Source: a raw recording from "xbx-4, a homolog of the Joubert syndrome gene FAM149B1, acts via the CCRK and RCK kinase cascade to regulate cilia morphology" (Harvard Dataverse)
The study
The authors study XBX-4, the worm homolog of the Joubert syndrome protein FAM149B1, in sensory cilia. The collection holds live GFP time-lapses of AWA, amphid and phasmid cilia in wild type and in dyf-18 mutants (DYF-18 is the worm CCRK kinase), made for kymographs and particle velocities. It includes recordings used for kymographs and ones filed as not moving or discarded; which group this one belongs to is not stated.

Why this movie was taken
It is one of several wild-type AWA recordings. It shows a live worm head, imaged at the cilia of the AWA olfactory neuron. Grey is XBX-4::GFP from a gpa-4-derived AWA promoter (inferred from the file name); dendrites and tissue autofluorescence may also appear. One focal plane, one channel, full field, 0.129 µm per pixel, 208 frames 0.307 s apart (0 to 63.6 s). No stimulus is recorded; age, immobilisation and orientation are unknown. Smoothed, fixed contrast, gamma 0.66, no bleach correction; the brightest spots may clip. The stack was probably motion-aligned, so shifting black edges and whole-image jumps or rotations may be artefacts.

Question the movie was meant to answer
Where is XBX-4::GFP in wild-type AWA cilia, and does any of it move along them, in which direction and how fast?

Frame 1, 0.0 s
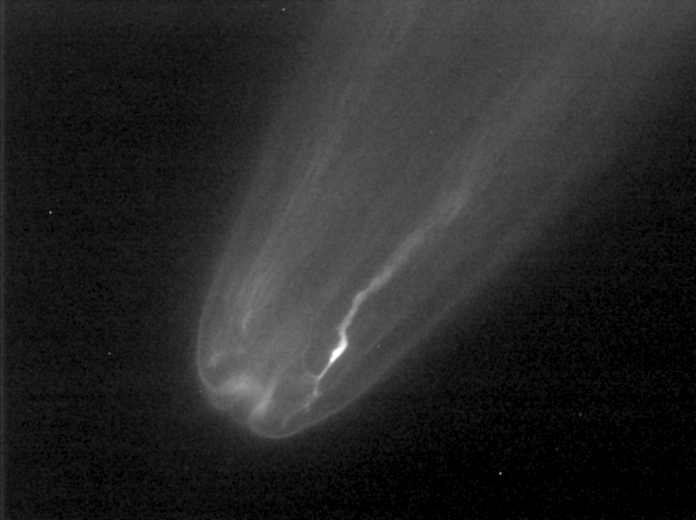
The AWA neuron smells attractive odours such as diacetyl through a cilium at the end of its dendrite, near the nose. In other work, the dendrite is known to end in a swollen periciliary compartment. Beyond it, a transition zone limits entry to the cilium, whose fine branches spread within a pocket of the amphid sheath glia. Kinesin-2 motors carry IFT trains outward along ciliary microtubules and dynein-2 returns them. Proteins can also enter by diffusion or stay anchored in place. The recording tests which of these applies to XBX-4, a relative of the Joubert protein FAM149B1.

Here XBX-4::GFP extends through one AWA dendrite and is strongest in a swelling near its end, probably the periciliary compartment and ciliary base, where the signal may clip. From there a thinner, dimmer process runs toward the nose with a small varicosity, and a fine curved side process appears to join it, consistent with AWA's branched cilium. XBX-4 therefore enters the presumed cilium but is concentrated at its base. Faint strands across the head may be the partner AWA out of focus, while the lip and cuticle glow is probably autofluorescence. One frame cannot show whether any XBX-4 is moving.

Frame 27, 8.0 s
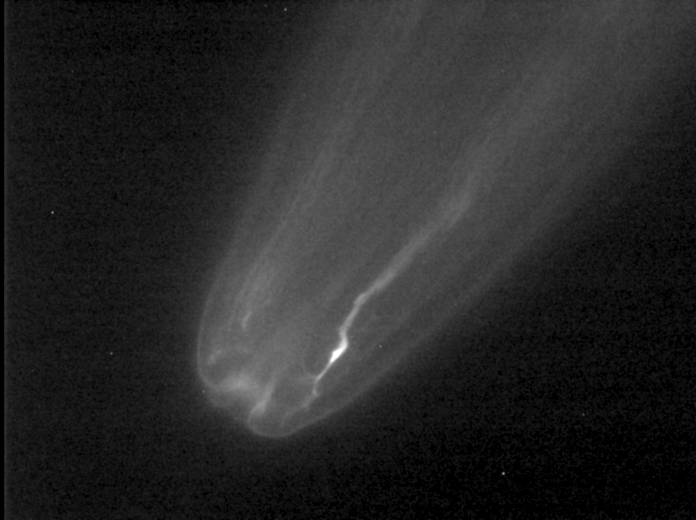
XBX-4 keeps essentially the same distribution over these eight seconds. The pool in the presumed periciliary swelling stays the brightest part of the neuron, and the thinner process toward the nose, its small varicosity and the curved side branch keep their arrangement. The head itself twitches slightly at about 7 s: the dendrite swings sideways about the ciliary base by a few tenths of a micrometre. The dimmer, less sharp far dendrite and fine distal strand at 8 s follow from that movement through the focal plane, not from XBX-4 leaving them.

A persistent base pool could mean that XBX-4 is anchored there, or that molecules entering and leaving are in balance. Steady brightness cannot separate these, and clipping may hide modest changes. In this interval I cannot separate any directed XBX-4 movement along the cilium from noise. This does not rule out IFT: in other C. elegans cilia, trains move outward at about 0.75 µm/s and inward at about 1.2 µm/s (PMC3112216), and faint ones could be lost against the steady signal and the twitch.

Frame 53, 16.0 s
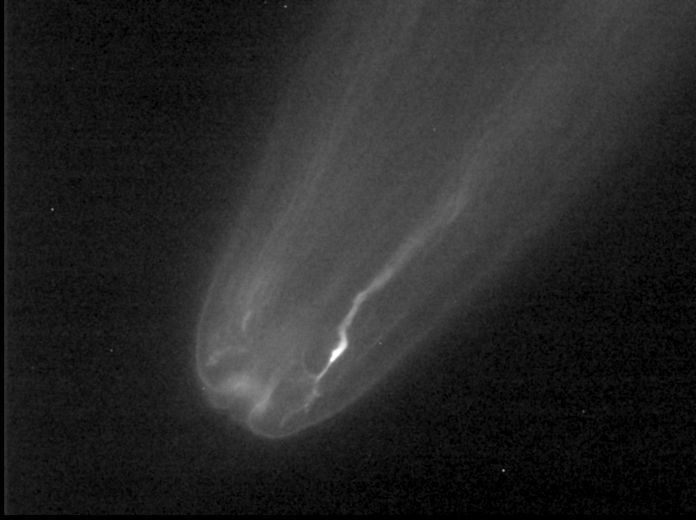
XBX-4 now shows faint outward movement in the first few micrometres of the cilium beyond the base. Along this stalk, small brightenings of only a few percent shift toward the nose at about 0.5 µm/s between 8 and 16 s, and no matching inward drift stands out. That direction and pace fit XBX-4 riding anterograde IFT trains, although nothing here labels a motor. The packets are a minor fraction: the pool at the presumed ciliary base stays as bright as at 8 s and does not empty into the cilium.

The far dendrite and the fine distal strand recover some of the contrast they lost in the twitch near 7 s, and the curved side branch is a little easier to trace. Returning focus explains this without new XBX-4 arriving or branches growing. A small bead stays at the earlier varicosity. It probably marks a local widening or branch point where XBX-4 lingers, since a moving train would not stay there for 16 s.

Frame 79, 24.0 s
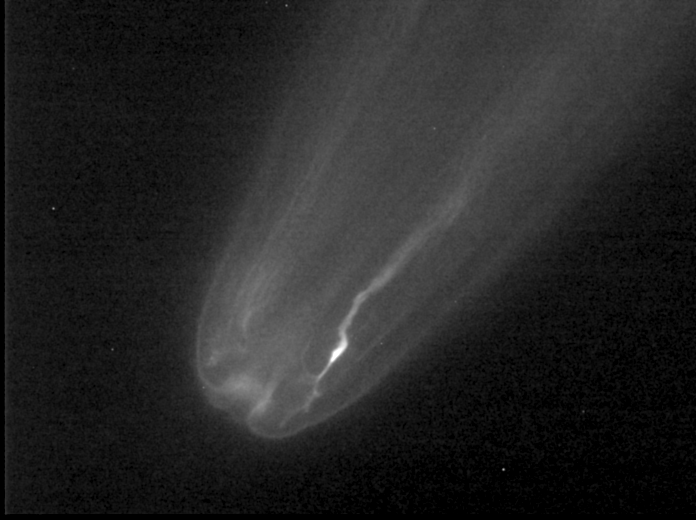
XBX-4 keeps its steady distribution through 24 s while probably still feeding a little protein outward. One faint brightening moves up the cilium from the base between about 17 and 20 s at roughly 0.65 µm/s, though outward movement is weaker in this interval than before 16 s. The pool at the base neither drains nor spreads, and the bead farther out stays at the same place on the distal process, which strengthens the case for a local widening or branch point over a travelling train. The curved side branch and the fine strand nearest the nose hold the contrast they had at 16 s.

The dendrite behind the base carries a smooth XBX-4 signal, with no separate packet moving toward the cilium. In other work, some ciliary membrane proteins travel down dendrites on vesicles. The even signal here would fit a largely soluble or finely dispersed protein that joins transport only at the ciliary base, but that is a guess.

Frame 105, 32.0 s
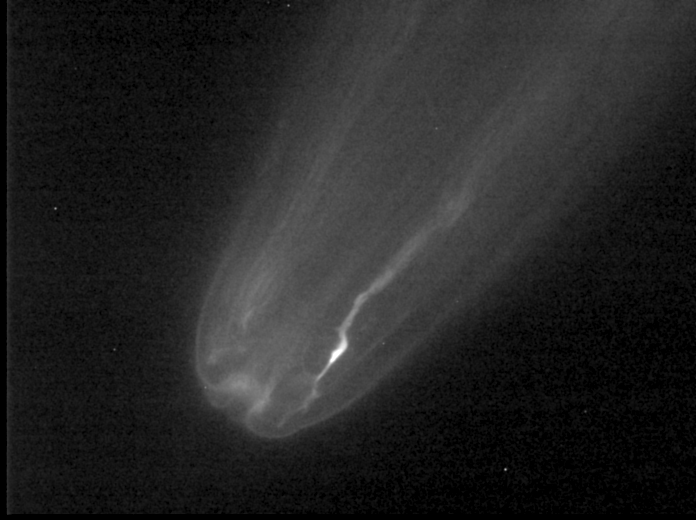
The worm's head twitches again near 29 s, this time more strongly. Within about a second the dendrite and the nose swing in opposite directions about the ciliary base by roughly half a micrometre, then relax over several seconds. The bead, the far dendrite and the fine strand near the nose dim as they leave focus or blur, then reappear. By 32 s the far dendrite is back at its earlier brightness but still displaced slightly sideways, so this is a moving animal and not withdrawal or delivery of XBX-4. The pool at the presumed base keeps its brightness. A weak outward drift of about 0.5 µm/s remains in the stalk, but the twitch makes it less certain here.

In other work, CCRK-family kinases such as DYF-18 shape AWA cilia and control cilium length, partly through IFT, and XBX-4 is placed upstream of DYF-18 (PMC9391949). A reservoir at the base could let XBX-4 act on components as they enter. Its distribution fits that idea but does not test it, and rapid exchange within the pool remains possible.

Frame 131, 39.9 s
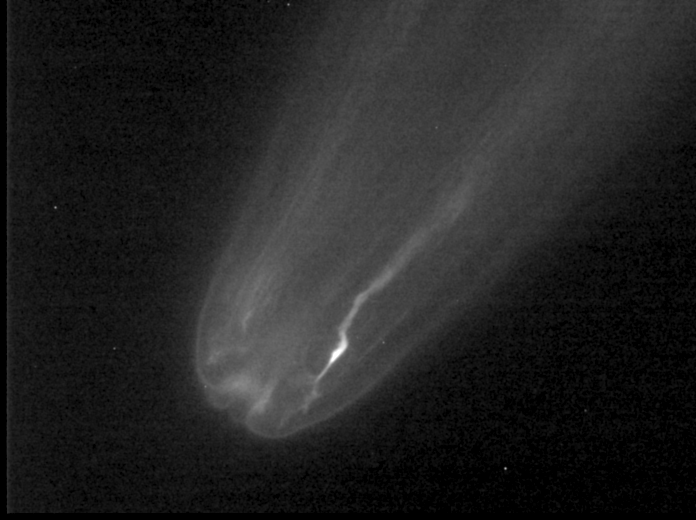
XBX-4 sends a clearer packet outward: between about 36 and 38.5 s a faint brightening, about 3% above the resident signal, moves 1 to 1.5 µm up the cilium toward the nose at roughly 0.5 µm/s. A motor-driven train explains such steady progress in one direction better than diffusion, which would spread the signal both ways. A hint of faster inward movement, near 1 µm/s, is too weak to claim. The pool at the base stays brightest, the bead keeps its place, and the far dendrite and fine distal strand hold about the brightness they had at 32 s as the head settles.

The step in brightness from swelling to cilium has now lasted 40 s. A freely diffusing protein would probably even out over a few micrometres within seconds, so binding at the base or a transition-zone barrier could maintain a real concentration difference, with trains carrying a small share across. The swelling is thicker than the cilium, however, so its brightness alone does not prove XBX-4 is enriched there.

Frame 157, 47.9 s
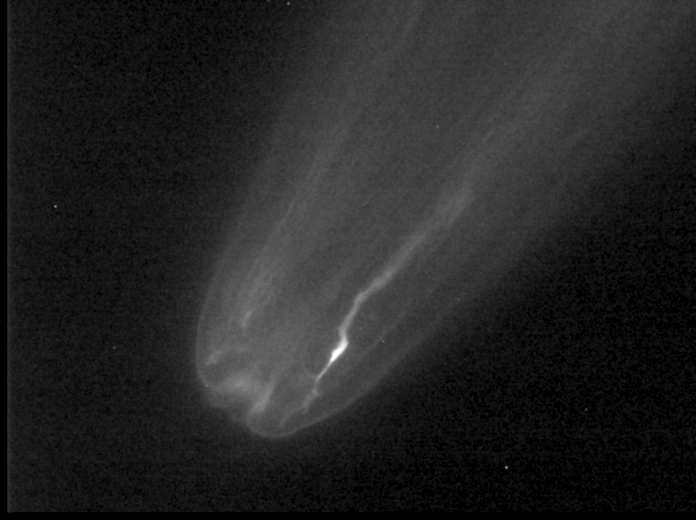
XBX-4 keeps its pool at the presumed AWA ciliary base through 47.9 s while another packet starts outward. From about 45.5 s a faint brightening leaves the base end of the stalk and advances about 1 µm toward the nose by 47.9 s, close to 0.45 µm/s. From about 46 s a separate faint streak seems to run the other way at about 1 µm/s. It may be XBX-4 returning by dynein-2, since retrograde IFT in other C. elegans cilia runs at 1.1 to 1.3 µm/s (PMC3112216), but one barely resolved streak is not enough to establish it.

The bead beyond the base stays put, so it is resident XBX-4 and not a train. The curved side branch is faint but meets the main process at the same junction as before, which supports a stable branch of the cilium. XBX-4 thus appears to reach at least one side branch, although I cannot tell whether it arrived by IFT or diffusion. The swelling is as bright as at 39.9 s.

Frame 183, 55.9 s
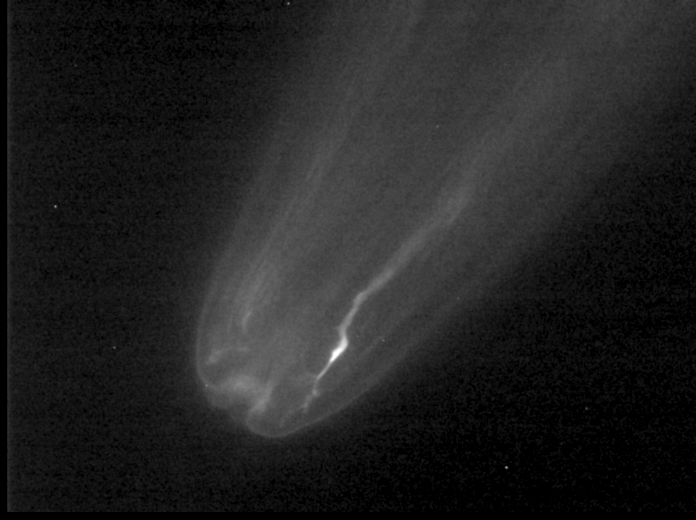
XBX-4 continues outward in small packets. The one that left near 45.5 s progresses up the stalk to about 50.5 s, and a second, fainter one follows between about 52 and 55.5 s at roughly 0.4 µm/s. Both move toward the nose, and no inward movement stands out in this interval. Repeated packets at a similar pace are what IFT trains carrying a few XBX-4 molecules each would give, although the movie has no IFT marker to confirm it.

The base pool dims by about 5%, mostly in one step near 50 s, while the stalk and bead do not fade with it. The bead and branch junction do not move. A slight focus change, added to bleaching of the whole head, explains the step more simply than a sudden release, because no packet carries nearly that much signal away from the base. The side branch keeps its course, which supports a stable ciliary structure that contains some XBX-4.

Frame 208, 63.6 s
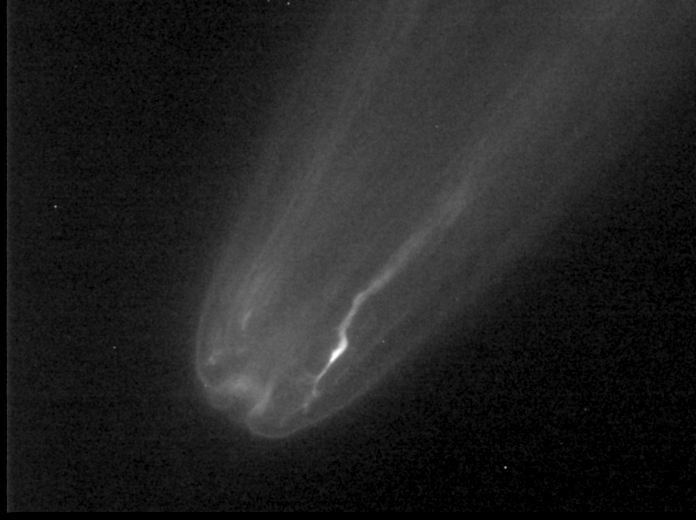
XBX-4 ends the recording with its clearest outward packet. Between about 57 and 61 s a brightening of nearly 4% moves from the base end of the stalk more than 1.5 µm toward the nose at about 0.4 µm/s. The overall distribution is nevertheless much as it began, with the brightest pool at the presumed AWA ciliary base and a weaker signal through the branched process. The side branch and bead are slightly fainter at 63.6 s but stay in place, and no signal builds up farther out, so bleaching and softer focus remain more likely than net export.

Over a minute, this favours a large pool held at the base by binding or by balanced exchange, with a small share carried outward again and again. The pace is slow for the outward trains of other C. elegans cilia (0.7 to 0.8 µm/s) and close to kinesin-II working alone, about 0.5 µm/s (PMC3112216). Return traffic is not established. Recovery after photobleaching could separate binding from exchange at the base.

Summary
AWA smells through a branched cilium at the end of its dendrite. In other work, a transition zone limits entry to such cilia, and kinesin-2 and dynein-2 carry IFT trains out and back. Here XBX-4::GFP fills the dendrite, is brightest in a swelling that is probably the periciliary compartment and ciliary base, and continues more weakly into the process toward the nose (0 s). That pattern lasts to 63.6 s: the base pool neither empties nor spreads, the bead beyond it stays put, and the side branch keeps its junction. Against this resident signal, faint packets of a few percent move outward along the first few micrometres of the cilium, most clearly at about 36 to 38.5, 45.5 to 50.5 and 57 to 61 s. The head twitches near 7 and 29 s, blurring and shifting the far dendrite and fine distal strand. These twitches, focus and bleaching explain the other brightness changes. XBX-4 therefore seems to sit mostly at the base, by binding or balanced exchange, while a small share is carried into the cilium.

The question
The movie answers this in large part. XBX-4 is in the AWA dendrite, brightest at the presumed ciliary base, and weaker in the cilium and probably one side branch. Without a ciliary marker, the base and transition zone are inferred, and the swelling's thickness and possible clipping prevent a measure of enrichment.

Some XBX-4 moves. Over all 208 frames, the signal in the stalk shifts toward the nose at about 0.5 µm/s, with single packets at about 0.4 to 0.7 µm/s. The same drift is absent from tissue beside the cilium and from the dendrite. Inward movement is not established: one streak near 46 s, at about 1 µm/s, is only suggestive. The tracks are too faint for a reliable count of trains, and movement past the bead is at most weak.

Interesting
1. The outward pace is slower than the 0.7 to 0.8 µm/s of trains driven by both kinesin-2 motors in other worm cilia and near the 0.5 µm/s of kinesin-II alone (PMC3112216). XBX-4 may ride trains that kinesin-II dominates in AWA. Confidence is moderate to high for direction and moderate for speed, but low for the motor. Two-colour imaging with an IFT protein, and kinesin-II and OSM-3 mutants, would test it.

2. The presumed side branch appears to curve back beside the ciliary base instead of running to the nose (0, 16 s). XBX-4 may enter recurved AWA branches. Confidence is low to moderate, because it could be the edge of neighbouring tissue. A membrane marker in AWA with z-stacks would test this.

3. XBX-4 is brightest in the part of the swelling nearest the cilium, where it tapers, throughout the movie. It may gather at a subdomain near the transition zone. Confidence is moderate for the pattern and low for the cause, given clipping and thickness. Unsaturated imaging with transition-zone and periciliary markers, plus a soluble fluorescent protein as a volume control, would test it.

4. A short streak and a fine curved strand persist across the head (0 to 63.6 s). They may be the partner AWA's ending at another depth. Confidence is low; autofluorescence is possible. Z-stacks of both neurons and a GFP-negative worm would distinguish these.

